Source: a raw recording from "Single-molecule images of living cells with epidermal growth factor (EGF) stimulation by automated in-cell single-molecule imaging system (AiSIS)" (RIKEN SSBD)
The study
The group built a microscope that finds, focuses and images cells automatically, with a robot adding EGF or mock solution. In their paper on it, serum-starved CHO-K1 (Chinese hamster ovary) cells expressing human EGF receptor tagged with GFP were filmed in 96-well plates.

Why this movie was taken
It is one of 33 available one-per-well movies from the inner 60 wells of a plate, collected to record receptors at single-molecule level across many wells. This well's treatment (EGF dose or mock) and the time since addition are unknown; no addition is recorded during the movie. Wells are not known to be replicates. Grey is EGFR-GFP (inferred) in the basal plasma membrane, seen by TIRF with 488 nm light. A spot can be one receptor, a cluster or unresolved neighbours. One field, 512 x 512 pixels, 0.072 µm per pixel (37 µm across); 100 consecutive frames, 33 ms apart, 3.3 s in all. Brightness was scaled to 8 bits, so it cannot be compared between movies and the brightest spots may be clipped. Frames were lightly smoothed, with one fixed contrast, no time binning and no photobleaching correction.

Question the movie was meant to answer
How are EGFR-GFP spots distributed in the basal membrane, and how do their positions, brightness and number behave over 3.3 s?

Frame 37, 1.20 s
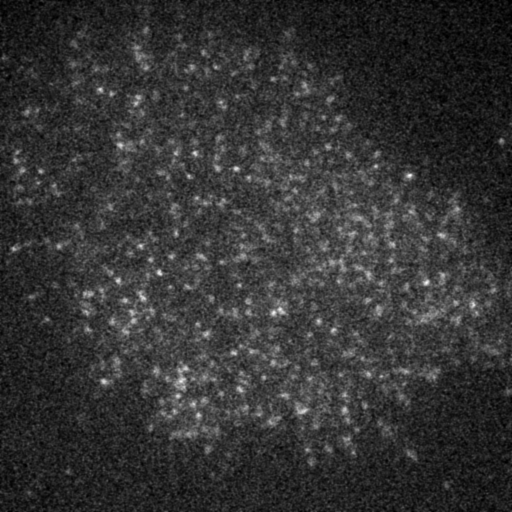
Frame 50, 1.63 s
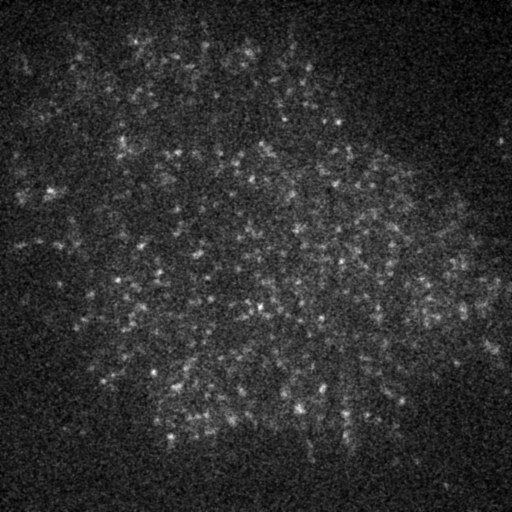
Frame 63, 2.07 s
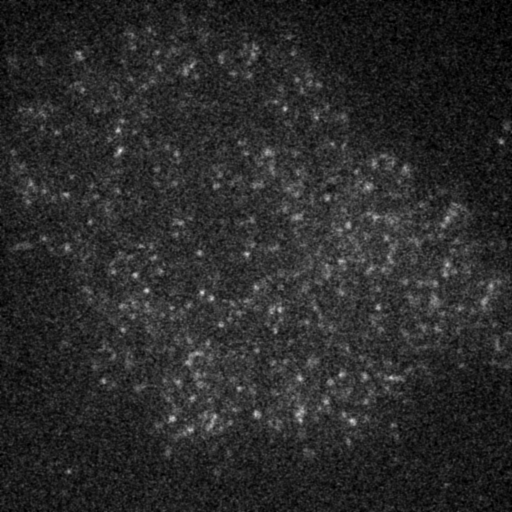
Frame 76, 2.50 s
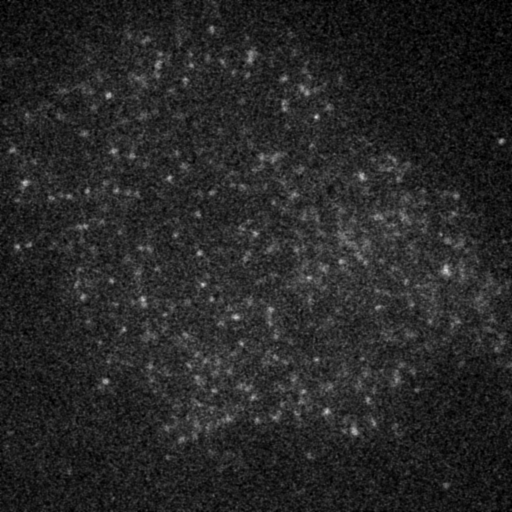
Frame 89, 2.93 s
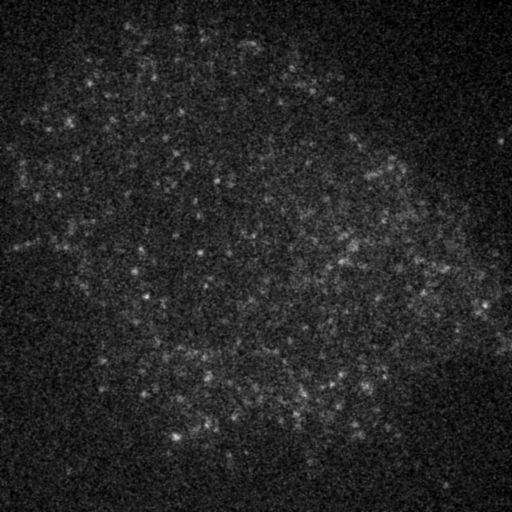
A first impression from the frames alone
A compact EGFR group with an arch or loop shape stays recognisable for about 1 s and shifts slowly. Seen in frames: from about 1.60 s receptors form a group here roughly 1-1.5 µm across. It can be refound at 1.77, 1.87, 1.97, 2.17, 2.23, 2.33, 2.43 and 2.53 s, with a weak remnant near 2.73 s. At 2.23 and 2.43 s its spots and the signal between them look like an arch or open loop. Its centre seems to move about 1 µm toward the cell middle, judged by eye. The notes do not describe it. Inference: a group of freely diffusing receptors would be expected to change its internal pattern completely within a few tenths of a second, so receptors may line the rim of something, such as a flat clathrin lattice, a small adhesion, a membrane fold or cup, or an actin-bounded corral. The slow shift could equally be different members entering and leaving a static crowded patch, and chance shapes are common at this density.

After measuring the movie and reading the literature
Arch-like receptor crowd: real, but not special
A loose, arch-like crowd of fluorescent EGF receptors really is visible for about a second, but the same cell has other crowds as strong and shapes more arch-like, so it looks like ordinary patchiness whose cause this movie cannot show.

The reader saw a crowd of EGFR spots shaped like an arch and lasting about a second. What would decide its cause, a second colour for membrane, clathrin or adhesions, does not exist here, and no other well could be opened. This is one group in one cell.

The crowd is there. At about (268,156) px several spots and hazy signal gather, most arch-like around frames 62-76. The local excess appears from frame 36, peaks in frames 71-75 and is weak by frame 95. It rises in raw grey levels while the surrounding membrane fades, and the disc holds about 3.5 times the usual number of detected spots. Drift, saturation and normalisation do not explain it. Averaging could sharpen the outline by joining moving spots, but the crowd shows in single frames.

It is not unique. It ranks about 6th of 138 places over 35 frames and is 1 of 3 sites that combine a long excess with a high peak. As an arch it ranks 3rd of 198 in its best long window and 6th to 9th in short ones. Injected arches were ranked first only when strong, so a faint true arch could hide. Its inner pattern fades much as in simulated diffusers, and 15-30% of real patches of equal contrast persist as well. The reported 1 µm shift becomes 0.6 µm with re-centring, partly reversed, or 0.2 µm in a fixed window.

Chance alone falls short. Uniformly spread, freely moving receptors calibrated to spot contrast made only 2 comparable sites in 24 runs, about 0.1 per cell area against 3 real. Adding unequal receptor brightness (3.6-4.3 sites) or a 20% uneven brightness field (3.3) is sufficient; blinking or a 12% field is not. I added these after seeing the shortfall and did not check that the simulated sites are many-spot crowds, so they show what could suffice, not what happened. Mobility inside rests on 4 tracks and cannot exclude mild trapping.

The source paper's passages that I read describe unequal spot brightness and three mobility states, but not micrometre groups. Topography making false clusters and EGFR at clathrin structures are published. I judge the group an ordinary member of this cell's patchiness; the claim of a shape-keeping structure is unsupported, and the cause of the patchiness is untested.

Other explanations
1. One local topographic event (a fold, or membrane nearing the glass for about 1 s): about 15%. For: raw excess rises and falls; topography is a published source of false clustering. Against: nothing here measures topography.
2. A genuine receptor-enriched patch (clathrin plaque, adhesion, actin corral) with members entering and leaving: about 12%. For: 3.5-fold spot density, and uniform free diffusion falls short. Against: the 4 tracks inside are not detectably slower (D about 0.09 against 0.12 µm²/s, p=0.87, very low power); it fades within about 1.5 s of its start, while flat lattices are described as long-lived.
3. Receptors lining the rim of one drifting object: about 2%. Against: not exceptional as an arch; fixed-window shift 0.2 µm.
4. Imaging artefact: about 1%. Against: small drift, few saturated pixels, smooth consecutive frame differences, excess present in raw grey levels. Averaging may sharpen the arch outline, since moving spots leave trails, but the group is visible in single frames.

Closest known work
Nearest, PMC6076334 (passages and a long section opened): same cell line, label and microscope; broad brightness and three mobility states, but clusters are oligomers within one spot and confinement is about 270 nm, not a 1-1.5 µm group. 
PMC11217499 (passages opened): membrane topography makes randomly distributed molecules look clustered; SMLM in HT29 cells, no arch followed over 1 s.
PMC4648588 (passages opened): EGFR switches between free, confined and immobile and aggregates in clathrin-coated pits when immobile; no micrometre shape.
PMC8850434 (passages opened): EGFR captured at flat clathrin lattices that grow after EGF; human HSC3 cells, clathrin imaged, long-lived.
PMC10170156 (search abstract only): EGFR confinement in tetraspanin nanodomains; smaller scale.
Left as new: only the one group in one cell, with no shown mechanism.

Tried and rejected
Well D3 would not open. First free-diffusion simulation lacked diffuse background, fluctuated about 2-6 times more than the real cell, and was discarded. Calibration to group-scale variance (1.9-9.5 sites per cell area against 8 real) is partly circular and is no longer relied on for counts. Spot-scale calibration in a check gave no equally long-lasting group in 5 of 8 runs and no equally good arch in 3 of 8; that made me run checks, which removed 'chance alone' as the explanation. Simulated group-scale variation also starts lower than real (0.10 against 0.17), consistent with lasting unevenness in the cell. Correlation against unmatched random patches made the group look special (top 2.5% at lag 4; 6% with shifts); contrast matching gives 15%. Run length against random discs (0.5-1.75%) is uncorrected for choosing the site by eye. Simulated fields are smaller than the cell; counts are scaled by area and coarse. The heavy tail and brightness fields were chosen after seeing the shortfall, so they show sufficiency, not cause.

